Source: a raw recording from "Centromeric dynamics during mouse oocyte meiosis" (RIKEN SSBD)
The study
Time-lapse imaging of mouse oocytes in meiosis, covering SUMO, PIAS ligases, Sgo2 and PP2A at centromeres, and centromeric cohesion.

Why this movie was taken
It is one of several recordings of oocytes expressing tagged SUMO1, SUMO2 or SUMO3, apparently so that the three can be compared. Here the protein is SUMO3 in its conjugatable (gg) form, going by the folder name; "NG" in the file name may mean the tag is mNeonGreen, but this is not stated. Left panel: fluorescence, a maximum projection of 10 planes 2.7 µm apart; green is tagged SUMO3, magenta is unnamed but probably H2B-mCherry (chromosomes). Right panel: transmitted light, middle plane only. Scale 0.085 µm per pixel, field 30 µm. 62 frames about 10 min apart, 0 to 609.8 min; 34 are missing and black. The stage at the first frame is not recorded, and no treatment is mentioned. Whole-field jumps are probably the microscope re-centring. Images are smoothed, gamma 0.8, with one fixed contrast per channel for this movie alone, so a weak channel may show mostly background; bleaching is uncorrected. The recording was not chosen for what it shows and may be uneventful.
Question the movie was meant to answer (inferred): where is tagged SUMO3 in the oocyte relative to the chromosomes, and does this change over the recording?

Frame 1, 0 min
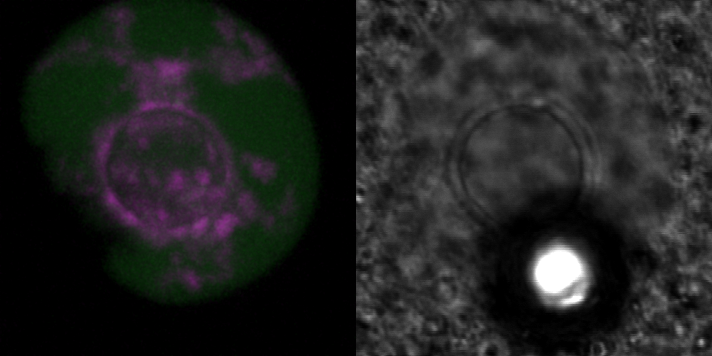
This is a mouse oocyte still arrested in prophase of meiosis I. The field is filled mostly by its large nucleus, the germinal vesicle, with granular cytoplasm around it in transmitted light. Chromatin, probably marked by H2B-mCherry, forms a rim around a smooth sphere about 11 µm across, the nucleolus, and extends as strands through the nucleus. This resembles the surrounded-nucleolus arrangement, which in other work marks fully grown oocytes ready to mature. The brighter clumps on the nucleolus are probably clustered pericentromeric heterochromatin. The refractile droplet is probably oil from microinjection.

Tagged SUMO3 fills the nucleoplasm, while the cytoplasm is near black and the nucleolus is dim; endogenous SUMO-2/3 is likewise mainly nuclear at this stage (PMC11496499). It is not quite uniform: chromatin carries on average about a quarter more SUMO3 than the nucleoplasm, most clearly in patches above and below the nucleolus, so some is probably chromatin-bound. The diffuse remainder cannot be separated into free SUMO3 and conjugates on many soluble proteins, but conjugatable SUMO3 is generally attached to nuclear proteins by E3 ligases such as PIAS.

When arrest lifts, Cdk1 activity normally dismantles the nuclear envelope, the bivalents condense and align on a spindle, and separase removes arm cohesin while Sgo2–PP2A protects the centromeric pool until meiosis II. The recording should show whether SUMO3 stays diffuse, disperses, or gathers on chromosomes and centromeres as this unfolds.

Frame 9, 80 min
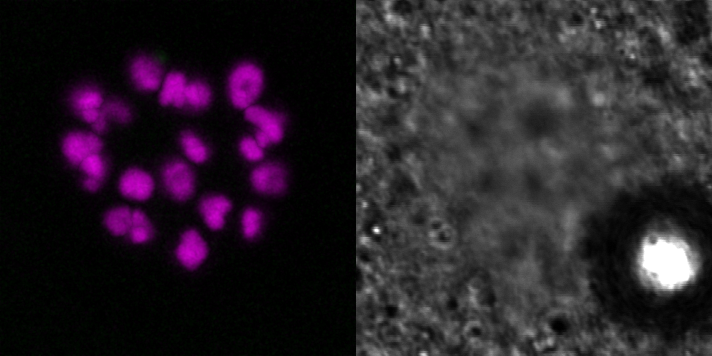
The oocyte has left prophase arrest and entered prometaphase I. Within these 80 minutes the nuclear envelope has broken down and the nucleolus has dissolved, since its outline and chromatin rim are gone. The chromatin has condensed into roughly 16–20 compact bodies, some overlapping in projection, which fits the 20 bivalents of a mouse oocyte. One is a ring, the shape expected when chiasmata hold homologues together near both ends. The bivalents are scattered over about 19 µm with no plate, so the spindle, unlabelled here, has probably not yet organised them. They lie in a smoother, organelle-poor zone where the nucleus was.

Tagged SUMO3 has fallen to near background. Release of the nucleoplasm into a much larger cytoplasm would dilute it more than tenfold, which could explain this without SUMO3 being destroyed or deconjugated. One faint but distinct SUMO3 body about 1 µm across remains, beside a bivalent rather than on its chromatin. It could be a leftover nuclear SUMO3 body that has not yet dispersed, or early recruitment near a chromosome; a single spot without a partner on any other bivalent does not support general centromeric enrichment.

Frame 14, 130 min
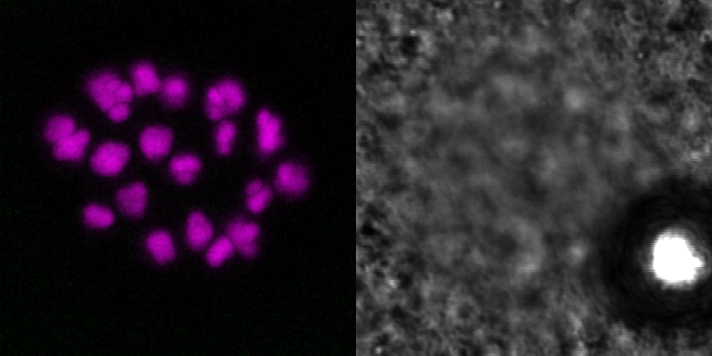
The oocyte is still in prometaphase I, and its bivalents are being rearranged but not yet aligned. They have changed places and orientation over these 50 minutes, and the group has widened from about 19 to 22 µm along one axis while staying about 18 µm across the other. A microtubule ball pushing chromosomes outward as it grows could produce this, as described in other mouse oocytes, but the spindle is unlabelled, and rotation of the group or drift could contribute. Several bivalents still lie in the interior in projection, so there is no plate, and slow alignment is normal for mouse oocytes, which build stable kinetochore attachments over hours.

The bivalents remain compact, many with two or more lobes, and none has visibly separated into homologues, consistent with arm cohesion still holding.

Tagged SUMO3 stays near background, with no focus on any bivalent. The faint trace at 80 min has not persisted or strengthened, which weakens its reading as early centromeric recruitment. Any chromosomal SUMO3 is below what this display can show.

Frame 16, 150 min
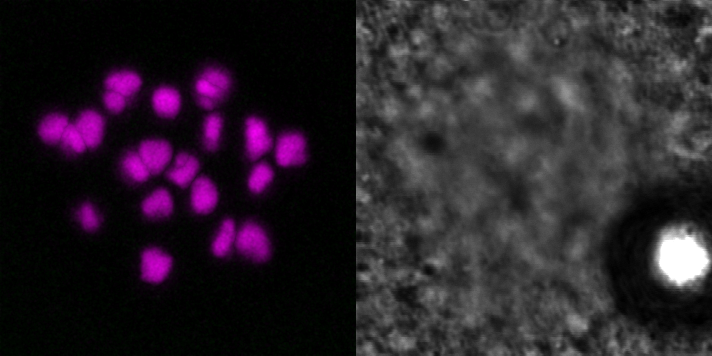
The oocyte is still in prometaphase I, and its bivalents are now shifting individually rather than spreading further as a group. Three interior bivalents have drawn close together, and a fourth has moved in about 3 µm from the edge to join them. Over the same 20 minutes, one bivalent at the opposite edge moved outward by 1–2 µm. These opposing moves within an almost unchanged outline, about 22 by 18 µm, make drift or whole-group rotation an inadequate explanation. Microtubules probably push and pull each bivalent separately through lateral contacts and unstable kinetochore attachments. The central cluster is not a plate, and because this is a projection, its members may lie at different depths on the surface of a microtubule ball.

Clefts between lobes remain narrow, with no sign that homologues have separated. Tagged SUMO3 is still at background, with no focus on any bivalent, so this repositioning occurs without detectable SUMO3 enrichment.

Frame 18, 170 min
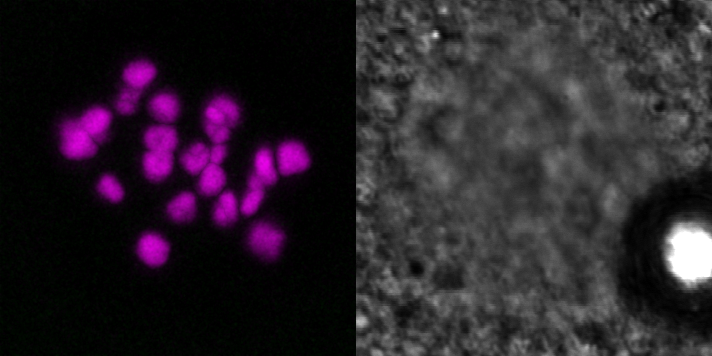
The oocyte remains in prometaphase I, and its bivalents are still exchanging neighbours rather than settling onto a plate. The central cluster seen at 150 min has proved short-lived. Two of its members have turned from side by side to stacked, while the third now touches a slender bivalent that moved inward. A touching pair near the edge has also split: one member moved about 2.5 µm inward and the other about 1 µm outward. Bivalents on opposite flanks moved in opposite directions, so partial rotation of the group may contribute, but it cannot explain pairs separating.

The group has stopped widening and may have narrowed by 1–1.5 µm along its long axis, with the interior more crowded. This could be early gathering by spindle microtubules, or simply a changed projection.

No bivalent has clearly split into homologues. Tagged SUMO3 still shows no chromosomal focus above background.

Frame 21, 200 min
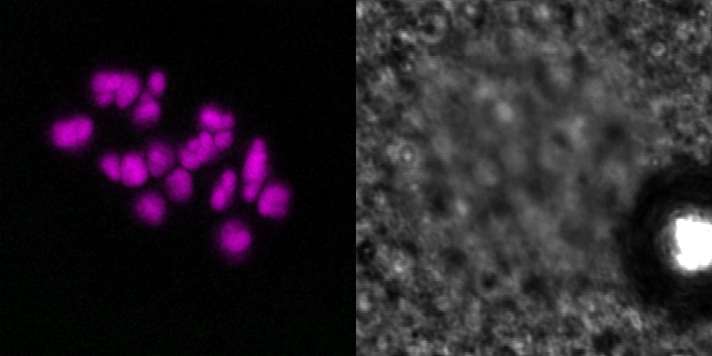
The oocyte is still in prometaphase I, but its bivalents are beginning to gather into a band. The group keeps an oblique length of about 20 µm, while its width across that axis falls from roughly 16 to 12 µm. One bivalent on the lower flank moved about 3.5 µm inward in successive steps. This suggests that the tentative narrowing at 170 min was early gathering. Microtubules are probably carrying bivalents toward the middle of a bipolarising spindle, as in the belt described in other mouse oocytes. The flanks also shifted partly in a clockwise sense, so rotation contributes, and tilting in depth could exaggerate the narrowing. Gaps remain, so this is not a metaphase plate.

Two slender bodies now point roughly across the band, as bivalents under pull from opposite poles might, although the longer one may be two overlapping bivalents. No homologues have clearly separated, and SUMO3 shows no chromosomal focus above background.

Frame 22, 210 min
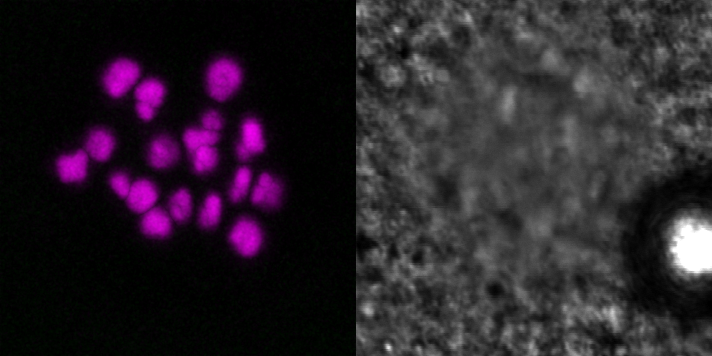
The oocyte is still in prometaphase I, and the gathering inferred at 200 min has not held. The bivalents have opened out from the band: their spread across it has returned from about 11–12 to about 16 µm, while its length stays near 19 µm. The narrowing is therefore better read as transient or partly a matter of viewing angle than as established congression. One large bivalent now stands alone on the upper flank, and several on the lower flank have shifted 1.5–2 µm outward together. Such coordinated opening could come from the whole group tilting in depth, perhaps turning a ring-like belt more face-on, or from microtubules pushing bivalents apart. The unlabelled spindle and the projection leave both possible.

The longer slender body now appears as two bodies several micrometres apart. Overlapping bivalents explain this better than one stretched bivalent, and no homologue separation is evident. Tagged SUMO3 remains at background, with no chromosomal focus.

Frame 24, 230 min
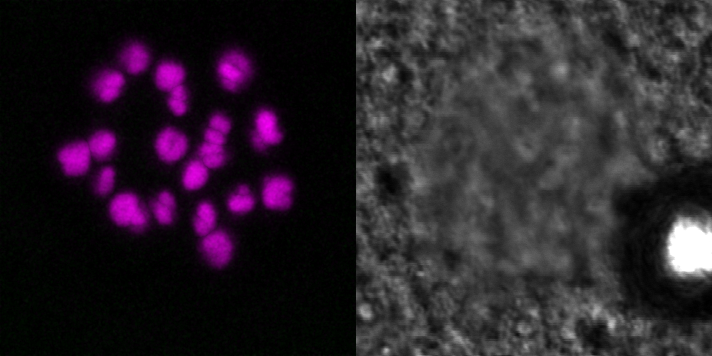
The oocyte is still in prometaphase I, and its bivalents have opened out further instead of returning to a band. The group's outline has grown from about 19 by 17 to 20 by 19 µm and is now nearly round, with most bivalents near its edge. A belt of bivalents around the spindle, seen more end-on, would look like this. So would bivalents spread over a microtubule ball, which would better explain those still projecting into the middle. Several on the upper and lower flanks also moved clockwise, so rotation contributes.

Neighbours still behave independently. Near the lower edge, a large bivalent met a slender one and then slid away, moving about 2.5 µm in all, as expected if attachments remain unstable. What looked like one large body on the upper flank resolved into two about 3 µm apart. Each is bivalent-sized and lobed, so overlap explains this better than homologue separation. The central bodies now form a chain, still touching.

Tagged SUMO3 shows no chromosomal focus above background.

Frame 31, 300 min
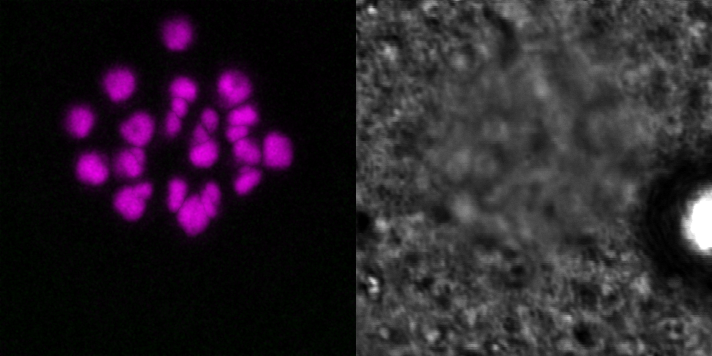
The oocyte is still in prometaphase I, about 4–5 hours after nuclear envelope breakdown, and most of its bivalents have drawn together again. Apart from one straggler, the group now measures about 19 by 14 µm, compared with about 20 by 19 µm at 230 min. The straggler sits about 4.5 µm from its nearest neighbour and probably has not congressed. Several slender bivalents, alone or in touching chains, now lie roughly along the group's short axis. Bivalents pulled toward opposite poles of a bipolar spindle would align this way. However, others remain round, the spindle is unlabelled, and the earlier narrowing reversed within 10 minutes, so tilting in depth could again contribute. The gaps between bivalents show that no plate has formed.

The 70-minute gap prevents individual bivalents from being followed reliably. Lobes remain in contact across narrow clefts, with no clear homologue separation. Tagged SUMO3 still shows no chromosomal focus, so any enrichment during this reorganisation is below what the display can show.

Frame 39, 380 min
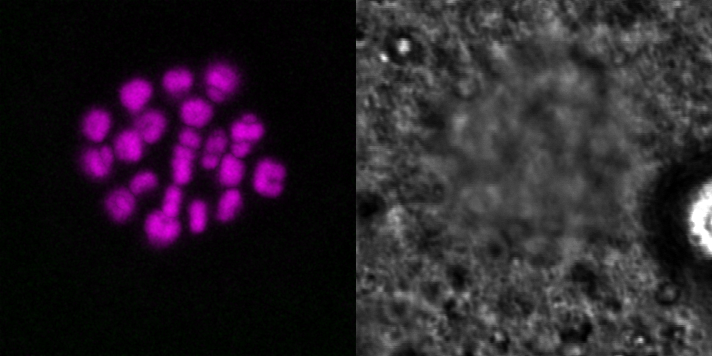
The oocyte is still in prometaphase I, but its bivalents are drawing into a more even group. The straggler rejoined the others: it moved about 2 µm closer to them within the first 10 minutes, then more slowly, and by 350 min it lay in the upper row. Microtubule capture followed by transport could explain this. The whole group now measures about 17 by 16 µm. The short-axis narrowing noted at 300 min has therefore not progressed to a plate.

Around 330–350 min, several slender bivalents lay nearly parallel across the lower half, as expected when homologous kinetochores are pulled toward opposite poles. By 380 min that row had broken up, and some slender bodies now run end to end through the centre. This suggests partial, unstable biorientation, although bivalents at different depths could also line up in projection. The rounder bivalents may be seen end-on.

One bivalent shows a cross-like shape, consistent with homologues still joined by a chiasma. No homologues have clearly separated, and SUMO3 remains at background.

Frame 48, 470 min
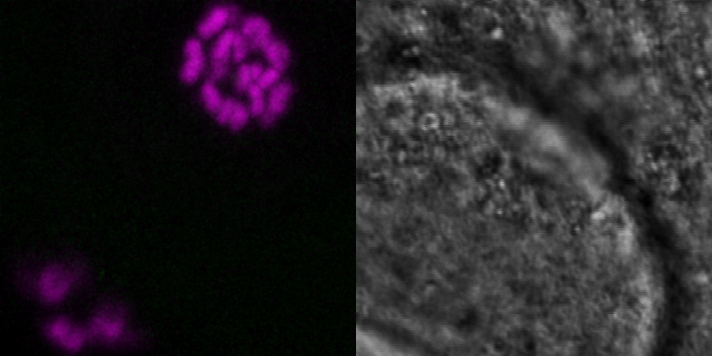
The oocyte has completed anaphase I and divided, apparently extruding its first polar body. By 470 min its chromosomes form two sets about 25 µm apart in projection, on opposite sides of a curved cell boundary in transmitted light. The rounded body enclosing the blurred set is probably the polar body, and the sharp set probably stayed in the oocyte.

At 400 min the bivalents were still joined, in a group about 15 µm across. Separase probably then cleaved arm cohesin, releasing the homologues, but the 70-minute gap hides anaphase. The sharp set is now a ring-like cluster about 10 µm wide, with slender bodies likely to be sister pairs held by protected centromeric cohesin. The other set's blur may reflect depth or decondensation.

Division at least 5 hours after envelope breakdown suggests the earlier "no plate" readings may have missed a plate viewed partly face-on or obliquely.

Tagged SUMO3 has begun to return to the chromosomes. It is faint, but the oocyte set stands nearly twofold above the cytoplasm beside it, in uneven patches that follow the chromatin, the strongest near the centre of the ring; at 400 min the bivalents showed no such pattern. Falling Cdk1 activity after anaphase may favour conjugation there. The patches are too coarse to call centromeres. None is detectable on the blurred polar-body set, and no SUMO3 lies between the sets.

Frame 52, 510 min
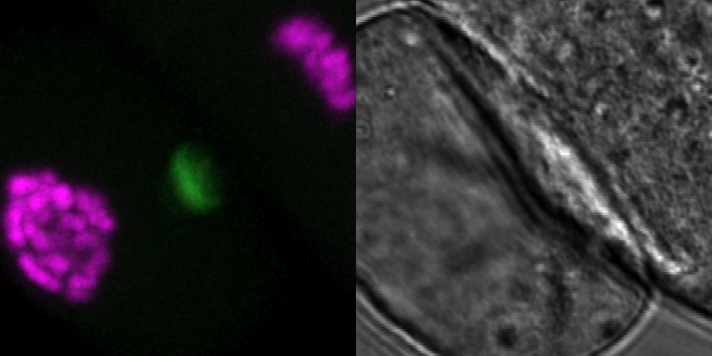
The two daughters of meiosis I now share a SUMO3-rich structure between their chromosome sets, probably the midbody left by the anaphase spindle. It is barely detectable at 480 min, faint at 490 min and clear by 510 min: a curved plate about 6 by 3 µm, roughly midway between the sets, along the cell boundary and across the former division axis. It gains roughly eightfold in total signal from 490 to 510 min while the cytoplasm not quite doubles, favouring recruitment, although movement into the imaged depth may contribute. Aurora B is SUMO-2/3-modified in mouse oocytes, but in that work endogenous SUMO-2/3 at anaphase I was seen only on chromosomes, not the midzone (PMC11496499), so the target here is unknown.

SUMO3 is also on both chromosome sets. It stands about twofold above nearby cytoplasm at 480 min, and uneven patches remain on both sets at 510 min as the cytoplasm brightens around them. Chromatin-wide conjugation between the divisions could produce this; centromeres cannot be singled out. The general rise probably reflects continuing synthesis of the tagged protein.

The polar-body chromosomes have come into focus as condensed slender bodies, so their blur at 470 min reflected depth rather than decondensation. The oocyte set, partly out of view, has changed from a ring to a compact bar, either turned edge-on or aligning toward metaphase II.

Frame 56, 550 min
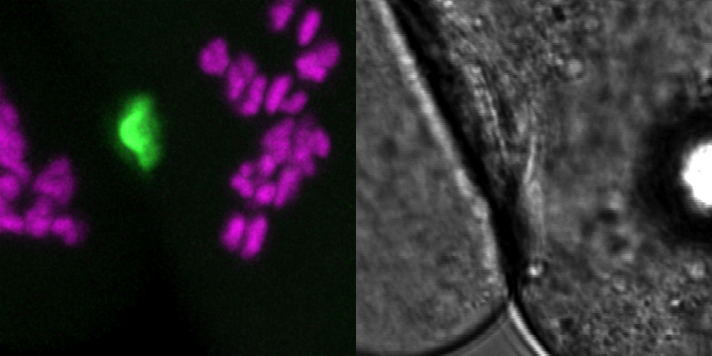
The oocyte chromosomes have dispersed from their compact post-anaphase cluster, as expected if the oocyte has entered prometaphase II. The bar at 510 min, about 10 µm long, is now a loose array spanning at least 21 µm, so that bar was probably a clustered set seen edge-on, not early metaphase II alignment. Tracking in other mouse oocytes found chromosomes up to 15 µm from the centre at this stage (PMC6680117). The refractile droplet on this side supports its identity as the oocyte. Many bodies appear as paired slender lobes, consistent with sister chromatids still joined by centromeric cohesin, although neighbouring chromosomes could also overlap. A reorganising meiosis II spindle probably moved them apart. The polar-body set, partly out of view, has also opened into clumps.

The probable midbody has become at least threefold richer in SUMO3, its centre now exceeding the display range. It measures about 7 by 4 µm and bulges toward the polar body, the direction in which the centralspindlin cap of mouse oocyte midbodies protrudes (PMC10654508). The chromosomes have not brightened, which strengthens the case for accumulation over focus alone. Faint fibrous streaks there in transmitted light could be residual midzone microtubules.

On the oocyte chromosomes SUMO3 has resolved into a few weak foci, some at the ends or edges of slender bodies. Mouse centromeres lie near chromosome ends, so these could be centromeric, but most chromosomes show none and no centromere marker is present.

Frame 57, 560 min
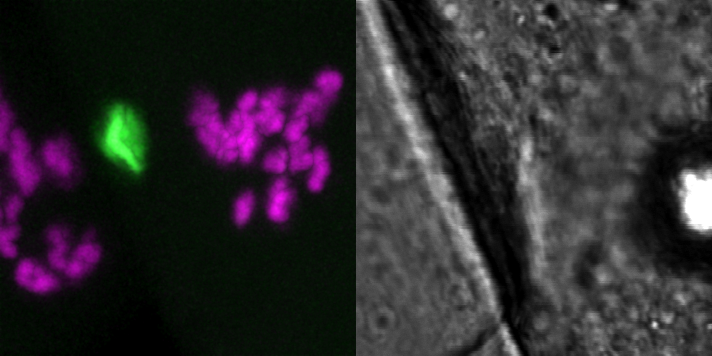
The oocyte chromosomes have drawn back together, so the dispersal at 550 min was not a steady spread. An array at least 21 µm long now measures about 13 by 13 µm, with both ends moving inward relative to the droplet. Meiosis II microtubules may be gathering the chromosomes, but such a large change in 10 minutes could also come from the whole array turning in depth. Gaps and mixed orientations show no metaphase II plate. Two slender bodies at the lower edge, about 1.7 µm apart before, now lie about 3 µm apart if they are the same pair. One now looks bilobed, so they are more likely neighbouring chromosomes than separated sisters. The polar-body set has opened into more distinct clumps, though part remains out of view.

The SUMO3-rich probable midbody keeps its size, about 6 by 4 µm, but its bulge has given way to a narrow bright ridge roughly parallel to the cell boundary. Reshaping or turning could explain this; its centre exceeds the display range, so further accumulation there cannot be judged.

A few weak SUMO3 foci remain on the oocyte chromosomes. The clearest sits at the tip of an isolated slender chromosome, where a mouse centromere would lie, and another runs along the edge of its neighbour. Only a minority of chromosomes carry one, so general centromeric enrichment is not shown.

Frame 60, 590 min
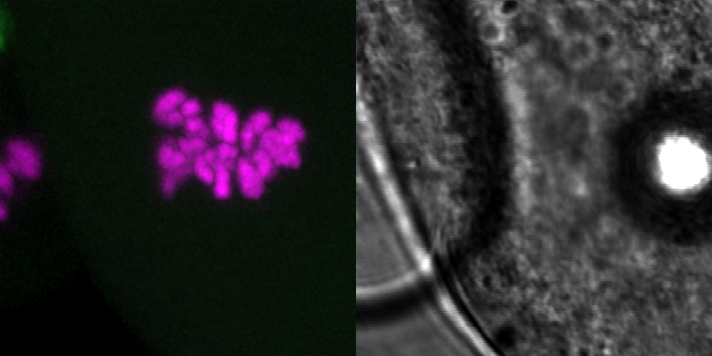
The oocyte chromosomes have drawn further together, which supports the gathering suggested at 560 min and fits ongoing prometaphase II. Over 30 minutes the set has narrowed from about 13 by 13 to 13 by 9 µm, and no bodies remain isolated below it. Many slender bodies now lie side by side across the band, some in closely apposed pairs that could be sister chromatids still held by centromeric cohesin. A meiosis II spindle could order them this way, but it is unlabelled, turning in depth could also narrow the set, and gaps leave metaphase II unproven.

The SUMO3-rich probable midbody now lies mostly out of view and no longer sits between the chromosome sets: it is at least 20 µm from the oocyte set's centre, compared with about 12 µm before. The reshaped cell boundary suggests that the polar body and oocyte turned relative to each other, or the midbody slid along their boundary. Its clipped, dimmer signal cannot show SUMO3 loss. Chromosomal SUMO3 has nearly merged with the cytoplasm, which has kept brightening: the set averages only about a tenth above its surroundings, and at most one weak focus remains. This could be loss of conjugates as meiosis II begins, or bound SUMO3 masked by the rising diffuse pool.

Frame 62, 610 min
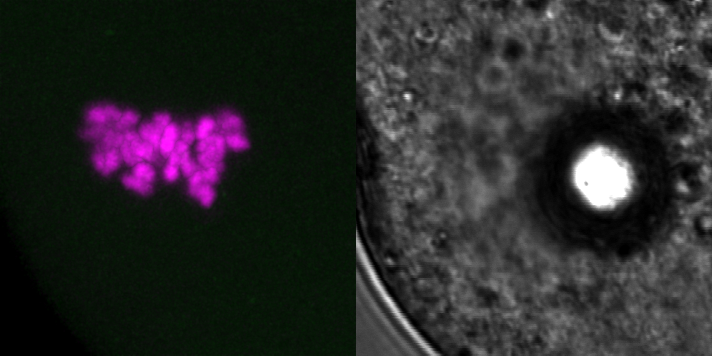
The oocyte remains in prometaphase II, and gathering of its chromosomes has largely stalled. The set measures about 14 by 9 µm, close to the 13 by 9 µm at 590 min. It was flattest at 600 min, but small groups still hang below the band, so this is a crowded, uneven array rather than a clear metaphase II plate. Gaps have partly closed and neighbours are harder to separate, perhaps as spindle microtubules keep repositioning chromosomes or the array turns in depth. No sister chromatids have visibly separated, consistent with protected centromeric cohesin.

The polar-body boundary abutted the chromosomes in projection until 600 min, then receded by roughly 5 µm. Turning of the two cells could explain this, as could a shifted imaging plane. The polar-body chromosomes and probable midbody are out of view, so their fate is unknown.

Diffuse SUMO3 in the cytoplasm has climbed to nearly half its original level in the germinal vesicle, from near background in prometaphase I. Dilution alone cannot account for that recovery, so the oocyte is probably still making the tagged protein. Against this pool the chromosomes are barely distinguishable, and the few small spots on them are matched by spots in the cytoplasm. Chromosomal SUMO3, evident after anaphase I, is therefore no longer resolved; weak centromeric SUMO3 remains possible.

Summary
The oocyte resumed meiosis, completed meiosis I and entered meiosis II. At 0 min it was in prophase arrest, with chromatin around the nucleolus and SUMO3 throughout the nucleoplasm, slightly denser on chromatin. By 80 min the nuclear envelope and nucleolus had gone, bivalents had condensed, and SUMO3 had fallen to near background, probably largely by dilution into the cytoplasm. From 80 to 400 min, bivalents shifted individually and the group narrowed, opened and narrowed again, without a clear plate. An unlabelled spindle making and losing attachments could explain this, although tilting contributes uncertainty. Homologues were still joined at 400 min and had separated by 470 min, with a probable polar body; anaphase itself fell in a gap. Separase normally cleaves arm cohesin here while centromeric cohesin is protected. SUMO3 then returned faintly to the oocyte chromosomes at 470 min and to both sets by 480 min, and a SUMO3-rich structure, probably the midbody, appeared between them. The oocyte chromosomes dispersed by 550 min, then regathered into an uneven array by 610 min, consistent with prometaphase II, while their SUMO3 patches faded into a brightening cytoplasm.

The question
The movie answers this partly. SUMO3 changes location clearly: nuclear, with slight chromatin enrichment, at 0 min; near background around condensed bivalents from 80 to 400 min; on the separated chromosomes from 470 min, about twofold above nearby cytoplasm at 470–480 min and in a few foci at 550 and 560 min; and, much more strongly, between the sets from 480 min. Cytoplasmic SUMO3 also recovers to nearly half the germinal-vesicle level by 610 min, probably through continued synthesis. The chromosomal signal is weak, and without a centromere marker it cannot be assigned to centromeres. Missing frames hide envelope breakdown and anaphase I. Sibling oocytes with the same construct vary: two show a similar absence then return of chromosomal SUMO3, one already shortly before anaphase I, while a third kept SUMO3 on its bivalents.

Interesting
1. SUMO3 gathers at the probable midbody after division, brightening from 480 to 550 min, when the display saturates. It could modify central-spindle or abscission proteins. I am confident of the enrichment, but less so of the structure and of conjugation. Test with tubulin and MKLP1 or Aurora B labelling, conjugation-deficient SUMO3, and acute SUMO E1 inhibition after anaphase.

2. SUMO3 reappears on chromosomes between the divisions (470–510 min), then narrows to a few foci by 550 min and fades by 590–610 min. Low Cdk1 activity between divisions could favour conjugation, and re-entry into M phase could reverse it; alternatively, rising cytoplasmic SUMO3 masks a stable pool. Confidence is good for the presence, low for centromeric position. Test with a centromere marker, conjugation-deficient SUMO3, and Cdk1 inhibition or sustained cyclin B.

3. Oocyte chromosomes spread from a bar about 10 µm long at 510 min to at least 21 µm at 550 min, then regathered, while the polar-body set also opened. Spindle reassembly could scatter chromosomes before meiosis II alignment, as tracked in other mouse oocytes (PMC6680117). Confidence is moderate, since turning changes apparent size. Test with volumetric imaging of tubulin and chromosomes, with and without microtubule depolymerisation after division.

